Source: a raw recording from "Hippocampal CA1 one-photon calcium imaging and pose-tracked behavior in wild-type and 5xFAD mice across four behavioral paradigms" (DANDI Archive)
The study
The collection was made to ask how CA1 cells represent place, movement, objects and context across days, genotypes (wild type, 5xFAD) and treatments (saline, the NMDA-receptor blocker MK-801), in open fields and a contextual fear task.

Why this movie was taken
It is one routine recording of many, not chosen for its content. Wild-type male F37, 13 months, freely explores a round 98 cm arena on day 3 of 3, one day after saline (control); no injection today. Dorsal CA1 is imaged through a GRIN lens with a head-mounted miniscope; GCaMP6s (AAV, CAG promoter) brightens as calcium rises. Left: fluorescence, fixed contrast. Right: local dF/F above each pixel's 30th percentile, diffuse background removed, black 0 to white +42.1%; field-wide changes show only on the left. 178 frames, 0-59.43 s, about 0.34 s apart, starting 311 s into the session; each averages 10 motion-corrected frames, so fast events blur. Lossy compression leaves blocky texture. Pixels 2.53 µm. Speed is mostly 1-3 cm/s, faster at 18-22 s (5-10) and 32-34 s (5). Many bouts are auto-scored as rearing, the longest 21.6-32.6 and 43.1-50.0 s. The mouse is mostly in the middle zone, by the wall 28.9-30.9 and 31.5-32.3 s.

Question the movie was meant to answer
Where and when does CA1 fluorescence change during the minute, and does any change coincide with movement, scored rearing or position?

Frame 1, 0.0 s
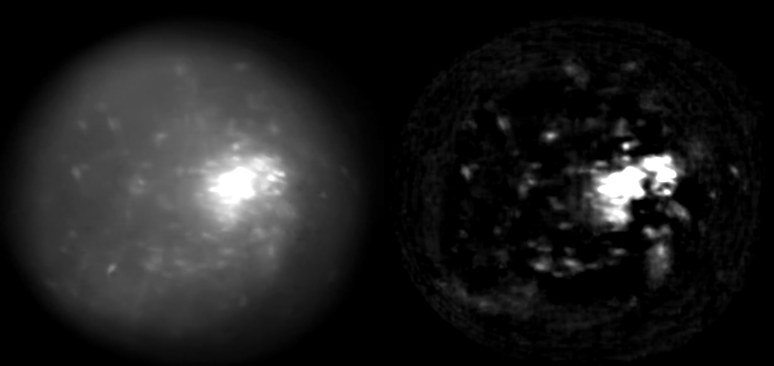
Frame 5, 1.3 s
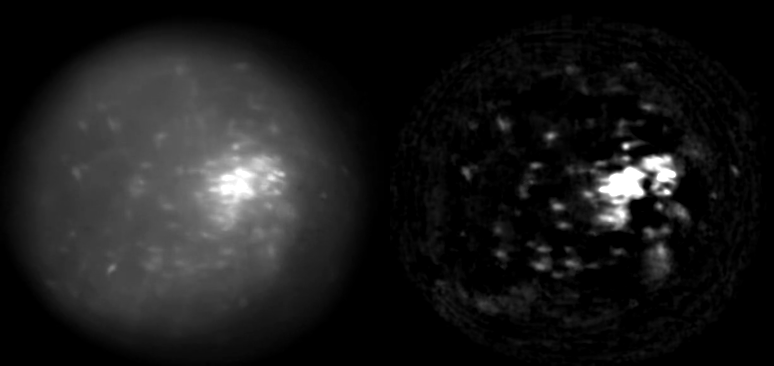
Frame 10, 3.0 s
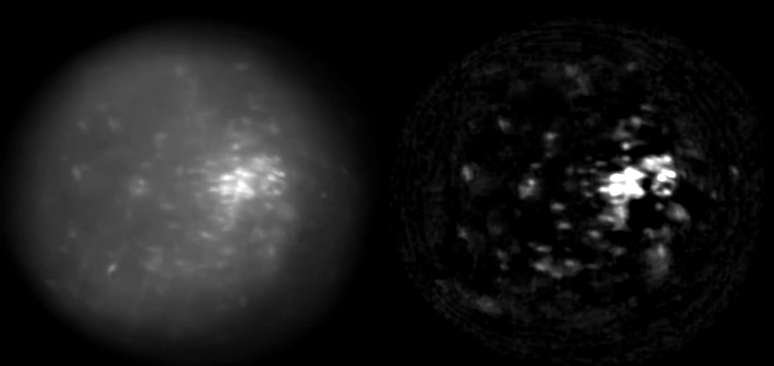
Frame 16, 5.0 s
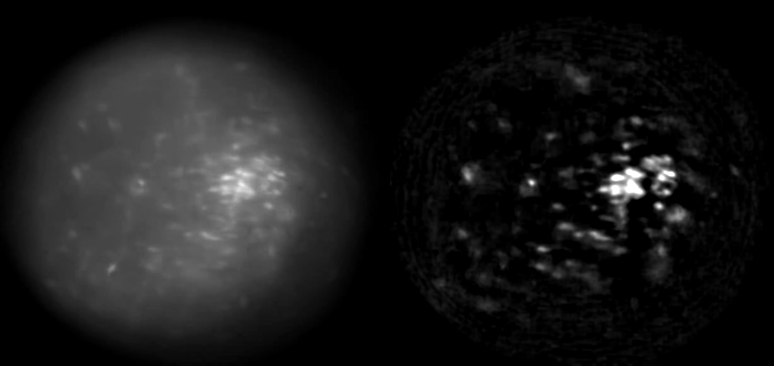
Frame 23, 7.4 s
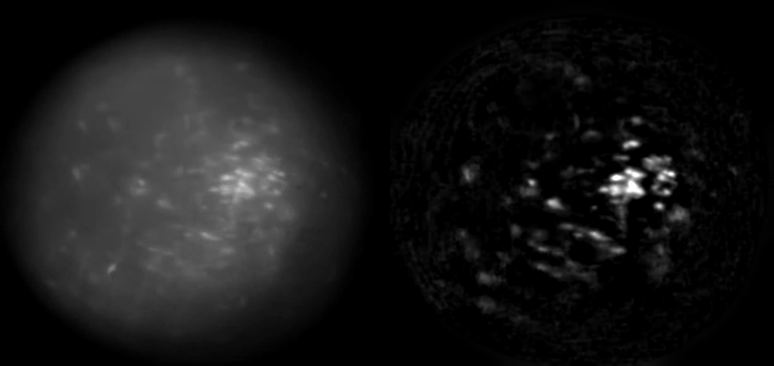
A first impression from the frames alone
A whole neighbourhood of cells drains together for more than 10 s. Seen: at 0 s many adjacent cells exceed the dF/F ceiling. Their haze goes first, then separate somata emerge and decline together, still visible at 15-17 s, with few obvious independent flare-ups inside the core. Known: GCaMP6s decay after a short burst lasts about a second or more, so this needs continued firing, a very large calcium load or impaired clearance. Spatially clustered co-activation is unusual for place coding. The summary says this mouse's clip from the day before opens on a similar patch at another site. Inference: a recurring hyperexcitable or microwave-like event, possibly linked to expression level. The onset was before the clip.

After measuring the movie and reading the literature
Patch of neighbouring hippocampal cells fades slowly together
The movie opens on a very bright, roughly 0.2 mm patch of neighbouring hippocampal cells that dims over about 10-15 seconds; it most resembles the slow local calcium 'microwaves' already known from virus-driven expression of calcium sensors, but its start and cause are not seen.

What could not be tested comes first. The patch's onset precedes the clip, and there is no field potential, histology or low-expression control. Its cause is therefore untested.

A block of neighbouring CA1 cells is strongly active when the clip opens: 163 µm across at dF/F above 1, 233 µm above 0.5. It falls to a sixth of its visible starting excess by 11 s. Motion, focus and lamp changes are excluded by steady registration, sharpness and distant brightness. The patch is real.

Several of the reader's details, and some of my own first numbers, weaken. Surrounding haze seemed to fade first, but the core was clipped; from 5.3 s all rings halve in 4.0-5.0 s. Events outside the patches halve in 5.0 s (n=54), so impaired clearance is not needed. Independent rises occur at 4/24 core and 10/65 outside sites, and small ones would be missed: injected 5-unit transients were found in 3/22 cells, 10-unit ones in 22/22. Scattered light inflated the patch's excess over later activity; in local contrast it is threefold at the median and above twofold in 14/22 cells. Of those 22 cells, 14 have later transients.

Two other events inform the reading. A second patch in this clip grows from 52 to about 205 µm, its centroid moving at 13-19 µm/s. Its front is faster, about 30 µm/s from half-rise and peak times and 41 from a plane fit, and its peaks come in two steps, so two clusters lighting in turn remains possible. The same mouse's earlier clip opens on a 263 µm patch elsewhere. That makes 3 events in 1 of 5 mice. The other four have no region above 85 µm at dF/F 0.3, but two reach 210 µm at 0.15.

Could processing produce this? The fixed display ceiling creates the flat top. Averaging ten frames hides fast bursts and may make separate firing look like smooth decline. One-photon scatter enlarges the patch. The 30th-percentile baseline changes dF/F, but the patch is plain in raw fluorescence. The excerpt cuts off the onset, and both F37 clips start on a bright patch, so how often such events occur cannot be estimated.

Size and centroid speed fit the AAV-indicator microwaves of PMC11265795: 200-300 µm, 5-25 µm/s, titre-dependent. I put this class at 70%. A local epileptiform burst, a glial contribution or a physiological ensemble remain. The record mentions no such event, and no dataset paper was found. What is left as new is the CAG promoter, the miniscope and the dataset. Next: play the full-rate video before 311 s, and count events per session.

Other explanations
1. Local interictal or epileptiform burst, not caused by the indicator (about 13%). For: clustered strong co-activation, two-step spread. Against: seconds-long rise, no field-wide spread. Needs LFP; not excluded.
2. Astrocytic or mixed glial calcium (about 7%). For: CAG is not neuron-specific; the second event is diffuse with few resolved somata. Against, for the first patch: discrete soma-like spots, 14/22 with later transients. Not excluded for the second event.
3. Physiological ensemble (about 8%). For: decay no slower than other events, and only 14/22 cells exceed twice their later local maximum. Against: contiguous block of about 0.2 mm, mouse at 1-3 cm/s. Onset behaviour unknown.
4. Spreading depolarisation (about 1%). Against: confined to about 0.2 mm; cells active again within the minute.
5. Focus, illumination, motion or display artefact for the patch itself (about 1%). Against: checks. Display clipping does explain the flat top and most of the 'haze first' impression.
6. Impaired calcium clearance: unnecessary, since decay is within the range of other events, but not excluded, since indicator kinetics and continued firing cannot be separated at 3 Hz.

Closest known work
PMC11265795 (opened, keyword passages), the nearest: aberrant Ca2+ microwaves in CA1 and CA3 after AAV synapsin-driven GCaMP6s/6m/7f or R-CaMP; 200-300 µm, 5-25 µm/s, plateau-like, titre-dependent, absent in transgenic lines. Same: CA1, GCaMP6s, titre order, size, slow spread. Differs: two-photon, AAV1/9-synapsin; here one-photon miniscope, AAV-DJ-CAG, freely moving, 13 months, front speed partly above range. Left as new: promoter, microscope and dataset only.
PMC10998915 (opened, passages): viral GCaMP6s in dentate gyrus induces tonic-clonic seizures; different region and generalised seizures.
PMC8775446 (opened, passages): AAV-DJ-CAG-GCaMP6s, CA1 one-photon imaging; no waves in passages read.
PMC12405281 (opened, passages): 5xFAD CA1 miniscope, Syn-GCaMP6f; no microwave report in passages read.
PMC6418290 (not opened, abstract only): epileptiform calcium by photometry after kainate.

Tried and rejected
Travelling front from first patch to second site: gap between y 230 and 250 px, no continuous front. Haze decaying before core: disappears once clipped frames are left out. Exponential time constants on local-contrast traces: badly constrained. Early rise in some core local-contrast traces: clipping. Decay rate and flare counts as discriminators: no difference. 17/24 later-active core sites: the sites had been chosen partly on later activity, replaced by 14/22. Absence in other mice at any threshold: false at 0.15-0.2.

